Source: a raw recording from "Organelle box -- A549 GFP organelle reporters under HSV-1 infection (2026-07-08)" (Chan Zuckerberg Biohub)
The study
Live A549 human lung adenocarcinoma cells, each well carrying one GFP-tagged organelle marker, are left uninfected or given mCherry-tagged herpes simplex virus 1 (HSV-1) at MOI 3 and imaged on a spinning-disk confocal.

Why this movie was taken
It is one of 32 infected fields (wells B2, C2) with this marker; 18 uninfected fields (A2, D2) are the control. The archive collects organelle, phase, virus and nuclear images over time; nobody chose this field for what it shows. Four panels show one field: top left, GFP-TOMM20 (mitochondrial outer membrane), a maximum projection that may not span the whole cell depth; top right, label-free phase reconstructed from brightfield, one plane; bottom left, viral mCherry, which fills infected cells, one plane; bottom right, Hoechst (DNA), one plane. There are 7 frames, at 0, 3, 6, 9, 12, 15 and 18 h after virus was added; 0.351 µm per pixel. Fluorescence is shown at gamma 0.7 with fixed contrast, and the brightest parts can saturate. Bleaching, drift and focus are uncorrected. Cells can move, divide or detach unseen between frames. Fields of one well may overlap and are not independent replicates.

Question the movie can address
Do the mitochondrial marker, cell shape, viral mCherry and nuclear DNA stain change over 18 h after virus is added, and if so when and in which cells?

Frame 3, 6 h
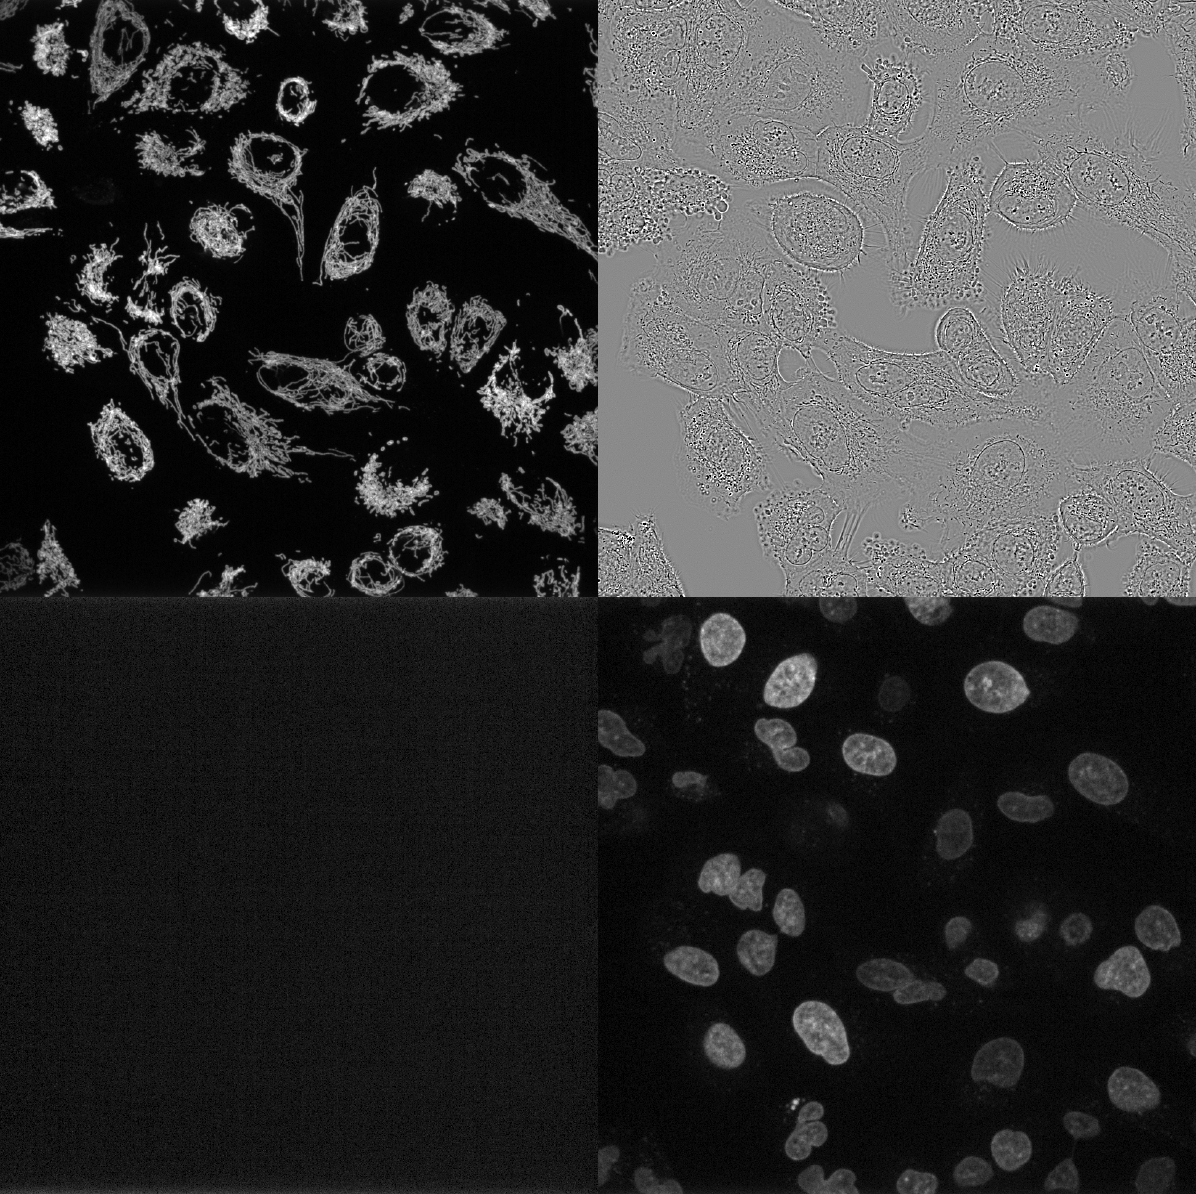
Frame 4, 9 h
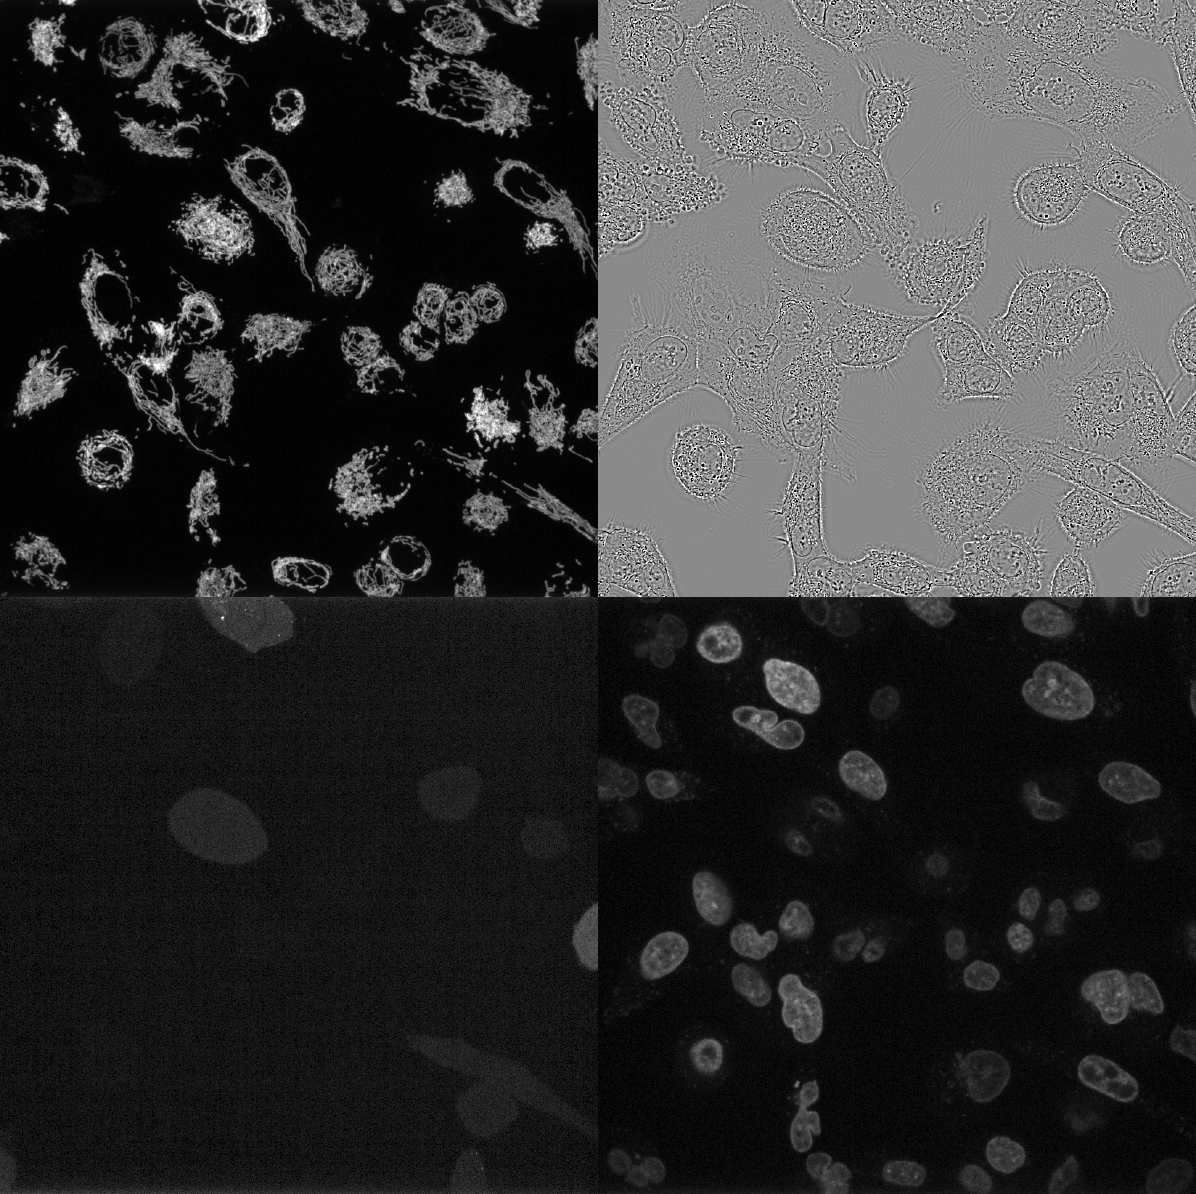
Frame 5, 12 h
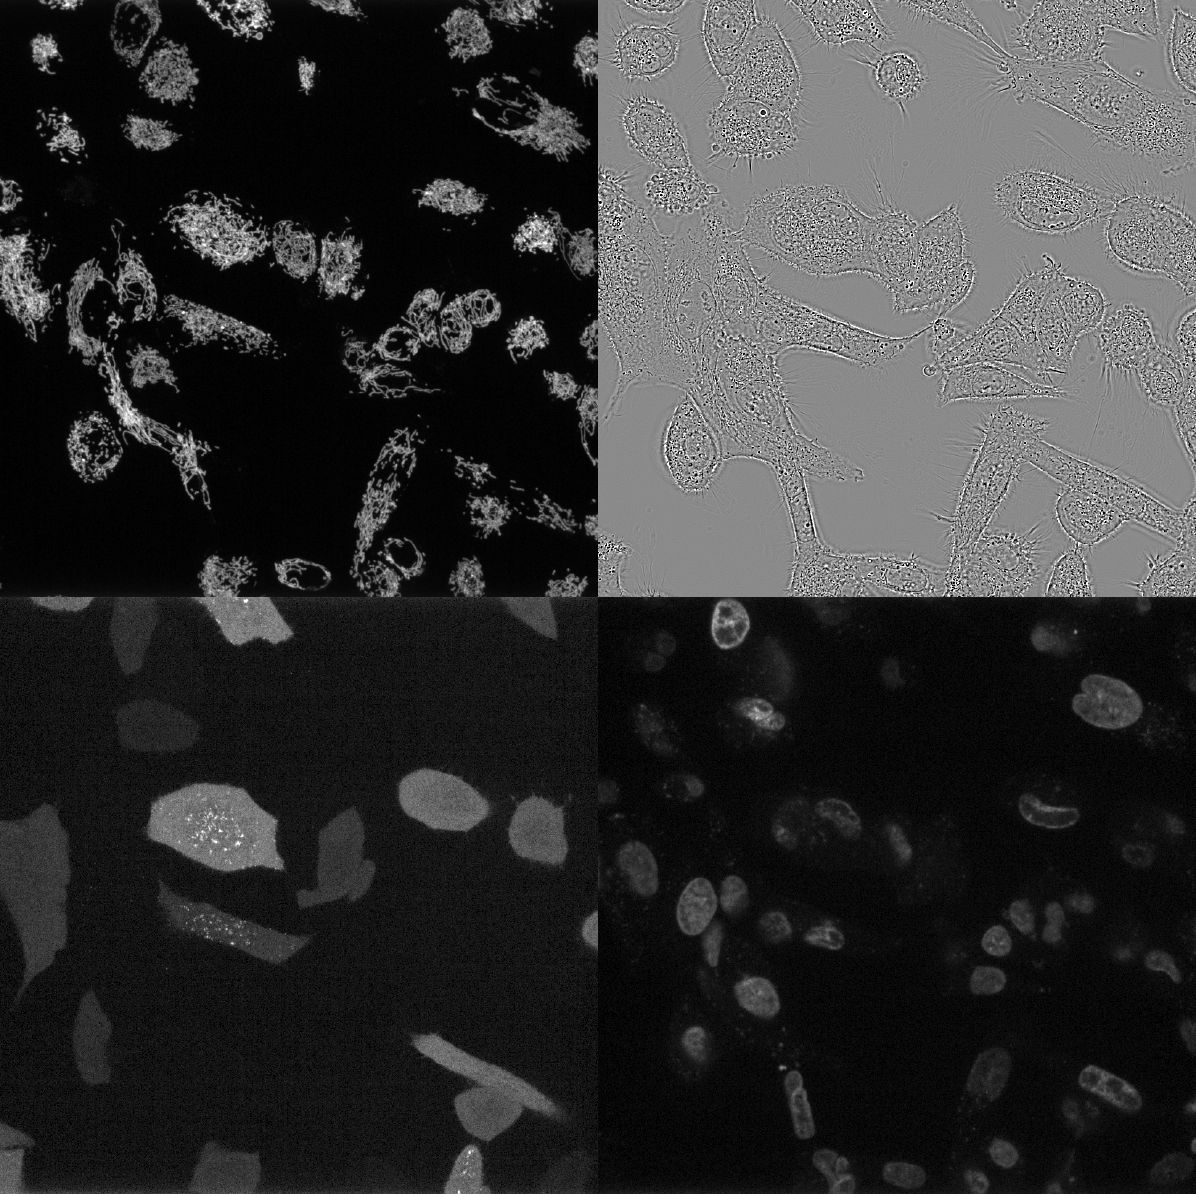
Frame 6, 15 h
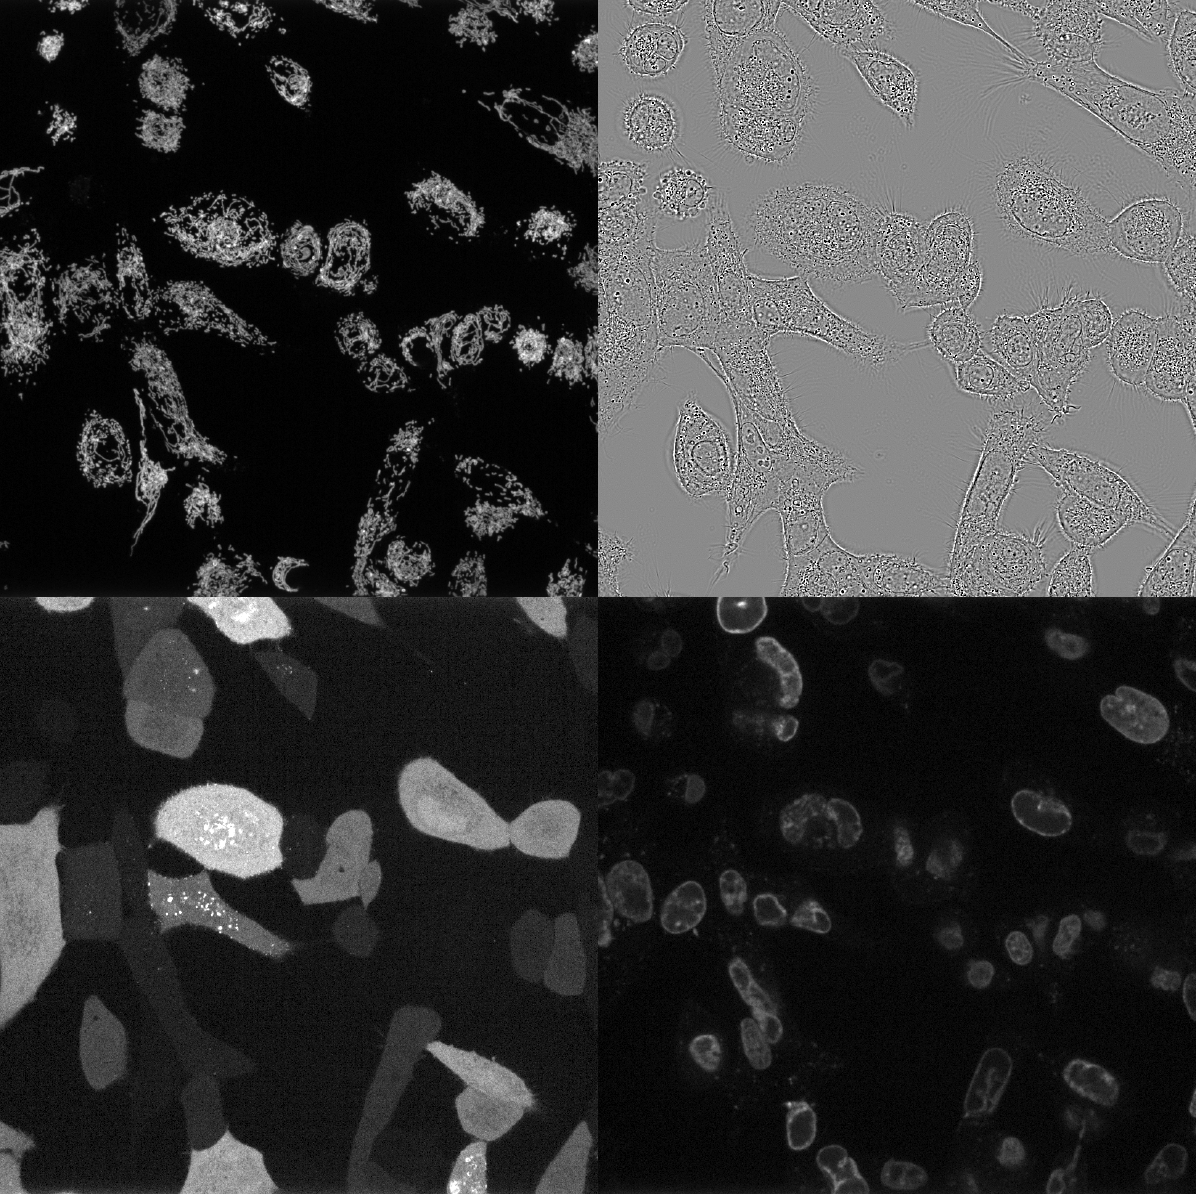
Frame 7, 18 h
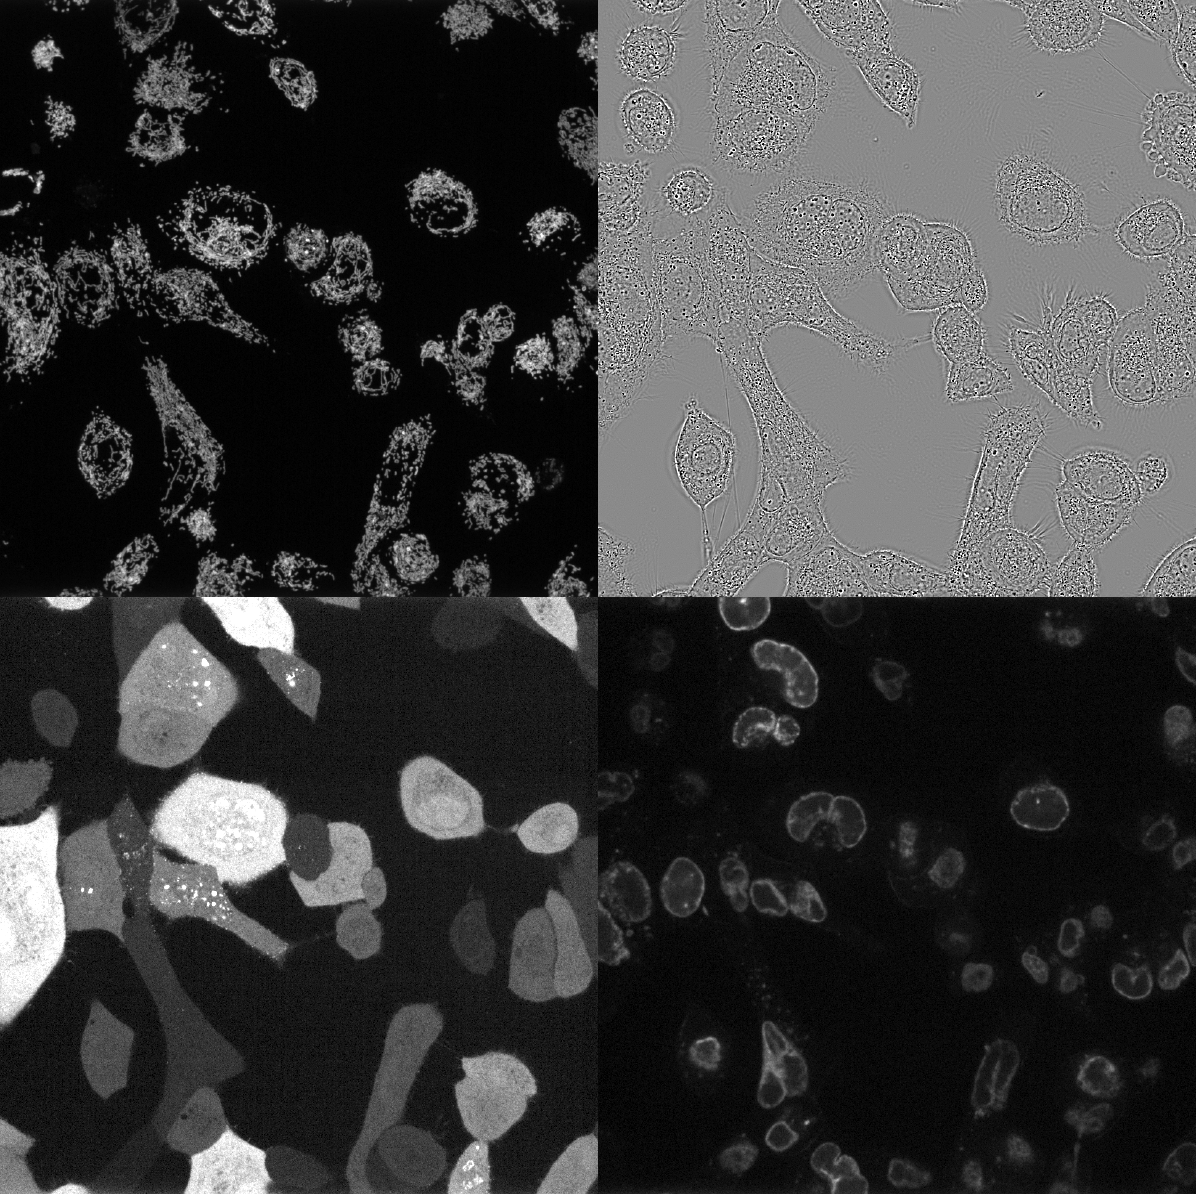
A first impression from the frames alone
MCherry puncta do not scale with total mCherry. Seen: at 15 h the elongated cell has many bright puncta over modest diffuse signal, while the much brighter left-edge cell shows few; the background describes only a reporter that fills cells. Saturation could hide puncta in the brightest cells at 18 h, but less so at 15 h. Inference: punctum formation depends on infection stage or cell state rather than concentration alone. Candidates are viral assemblies, condensates, aggregates, or mCherry delivered to lysosomes, where it resists acid and degradation.

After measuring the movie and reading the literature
Some infected cells show viral mCherry dots
In cells infected with a red-labelled herpes virus, a minority shows part of the red signal as bright dots, and how much red a cell holds did not predict which cells these were; what the dots are is unknown.

Two tests the mechanism needs could not be run: the mCherry construct is not stated, and there is no lysosome, capsid or aggregate marker. What the dots are, and why some cells have them, is therefore untested.

What is seen: reporter mCherry rises from about 9 h, and by 12 h an elongated central cell and its compact neighbour carry bright dots while the left-edge cell is smooth. The elongated cell has 20, 21 and 27 dots at 12, 15 and 18 h; the left-edge cell has none detected. At 12 h their diffuse levels are nearly equal (121, 109); at 15 h the smooth cell is 1.5 times brighter. Clipping is 1% or less in both at 15 h, and 71% of the elongated cell's dots are recovered when pasted into the smooth cell. At 18 h saturation makes the brightest cells uninformative. The reader's 9 h start and 'much brighter' are wrong.

The minority recurs in 3 of 3 other infected movies. Positive cells number 8/66, 20/86 and 25/104 at 12, 15 and 18 h, with diffuse levels not detectably different from negatives. This is not proof of independence: some alternative counts correlate weakly, in both directions, and if dots keep a fixed brightness, bright cells are read as positive only about half as often as dim ones (33 vs 61%). Both the true fraction and any modest rise with brightness could be hidden.

Status tends to last: counting each tracked cell once, 9 of 13 positive cells stayed positive after 3 h and 5 of 53 negative cells became so. Four losses and a continuous range of counts argue against an all-or-none switch. A first impression that dots brighten with the diffuse pool failed its check: detection thresholds rise with brightness, and with one common threshold no correlation remains significant.

Could the data handling create this? The mCherry panel is a single plane, not a projection; it can miss dots out of focus and cannot place dots in depth. Downsizing would blur small dots. Gamma was undone before measuring, and fixed contrast clips only the brightest pixels. Three-hour frames cannot follow single dots. Only 4 of 32 infected fields, from two wells, were measured.

In one C2 cell the dots lie within a cleared nucleus's Hoechst rim over 6 h, and 381 of 559 perinuclear dots overlie nuclear core against 291 expected; this favours aggregates or assemblies, but thickness can mimic it. Puncta slightly avoid mitochondria, as lysosomes also would.

The nearest paper opened, PMC3432071, reports aggregates of tagged VP26 in a growing fraction of infected nuclei. What is left as new is small: the comparison with diffuse level and the 3 h persistence. A new case of a known kind.

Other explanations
1) Lysosomal/autophagic mCherry, about 25%, perhaps for cytoplasmic puncta only. For: perinuclear clusters, slightly less mitochondrial GFP at puncta (-4.9 +/- 1.4, lower in 33/44 cell-frames). Against: apparently intranuclear puncta; no match with Hoechst (0.34 +/- 0.61) or phase. No lysosome marker: untested. 2) Mixed stock or coinfecting variant with fused mCherry, about 5-10%; untestable; 5 gains and 4 losses of status weaken it slightly. 3) Saturation, under 5% for the 12-15 h contrast; does explain loss of puncta in the compact cell at 18 h. 4) Detection sensitivity: real. At 15 h, spike-ins would call 61% of dim, 45% of mid and 33% of bright negative cells positive if spots keep absolute brightness, 57/60/70% if they scale. Positive fractions are therefore too low and the flat relation with brightness is only approximate: under absolute brightness, a true rise could be masked. 5) Focus: one mCherry plane can miss puncta and could produce some status switches; no z-stack to test. 6) Infection stage: a stage-only account is made less likely by the 12 h pair (diffuse 121 vs 109, 20 vs 0 puncta), one pair, not excluded. 7) Noise or inoculum: no spot above 60 units in any infected movie at 0-6 h. Remaining probability about 10% for unknown causes.

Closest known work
Nearest: PMC3432071 (opened, passages read): HSV-1 with fluorescent VP26 forms nuclear aggregates in a time-rising fraction of cells (one GFP-VP26/gD-mRFP strain: 25% of nuclei at 6 h, 70% at 10 h; parental virus in a few nuclei by 12 h), depending on tag, cell type and infection progression, often without capsids. Same: a subset of cells, bright bodies. Differs: known capsid fusion, Vero/BHK cells; here an unstated construct described as cell-filling, live A549, puncta also outside the nucleus. Left as new: only the per-cell comparison of puncta with diffuse reporter level and their 3 h persistence. PMC12716837 (opened): gM-mCherry vesicles and particles at juxtanuclear assembly sites, U2OS 16 h; a membrane fusion. PMC12204162 (opened): HSV-1 nuclear aggregates (VICE domains); no matching mCherry reporter in passages read. PMC12153267 (opened): cell-to-cell heterogeneity of a Venus-Us11 reporter; no puncta result in passages read. PMC2752995 (abstract): VICE domains. PMC9278655 (abstract): common red proteins aggregate in neurons.

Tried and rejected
Low fixed-threshold counts confounded by noise; replaced by a noise curve and spike-ins. Amplitude-follows-diffuse mostly a threshold effect, withdrawn. A 16-of-82 interval analysis reused cells (66 neg-neg, 6 gains, 4 losses, 12 pos-pos); redone with each cell once. Tracking keeps only cells overlapping by IoU 0.5 or more and median <600, so moving, rounding or bright cells drop out, including the elongated cell from 12 to 15 h. No phase or Hoechst match at puncta. Size growth: elongated cell median 19, 25, 24.5 px, inconclusive. First colocalisation script failed on a crop mismatch. Segmentation merges some neighbours (e.g. C_2_2 at 9 and 18 h), so counts and per-cell shares are approximate.

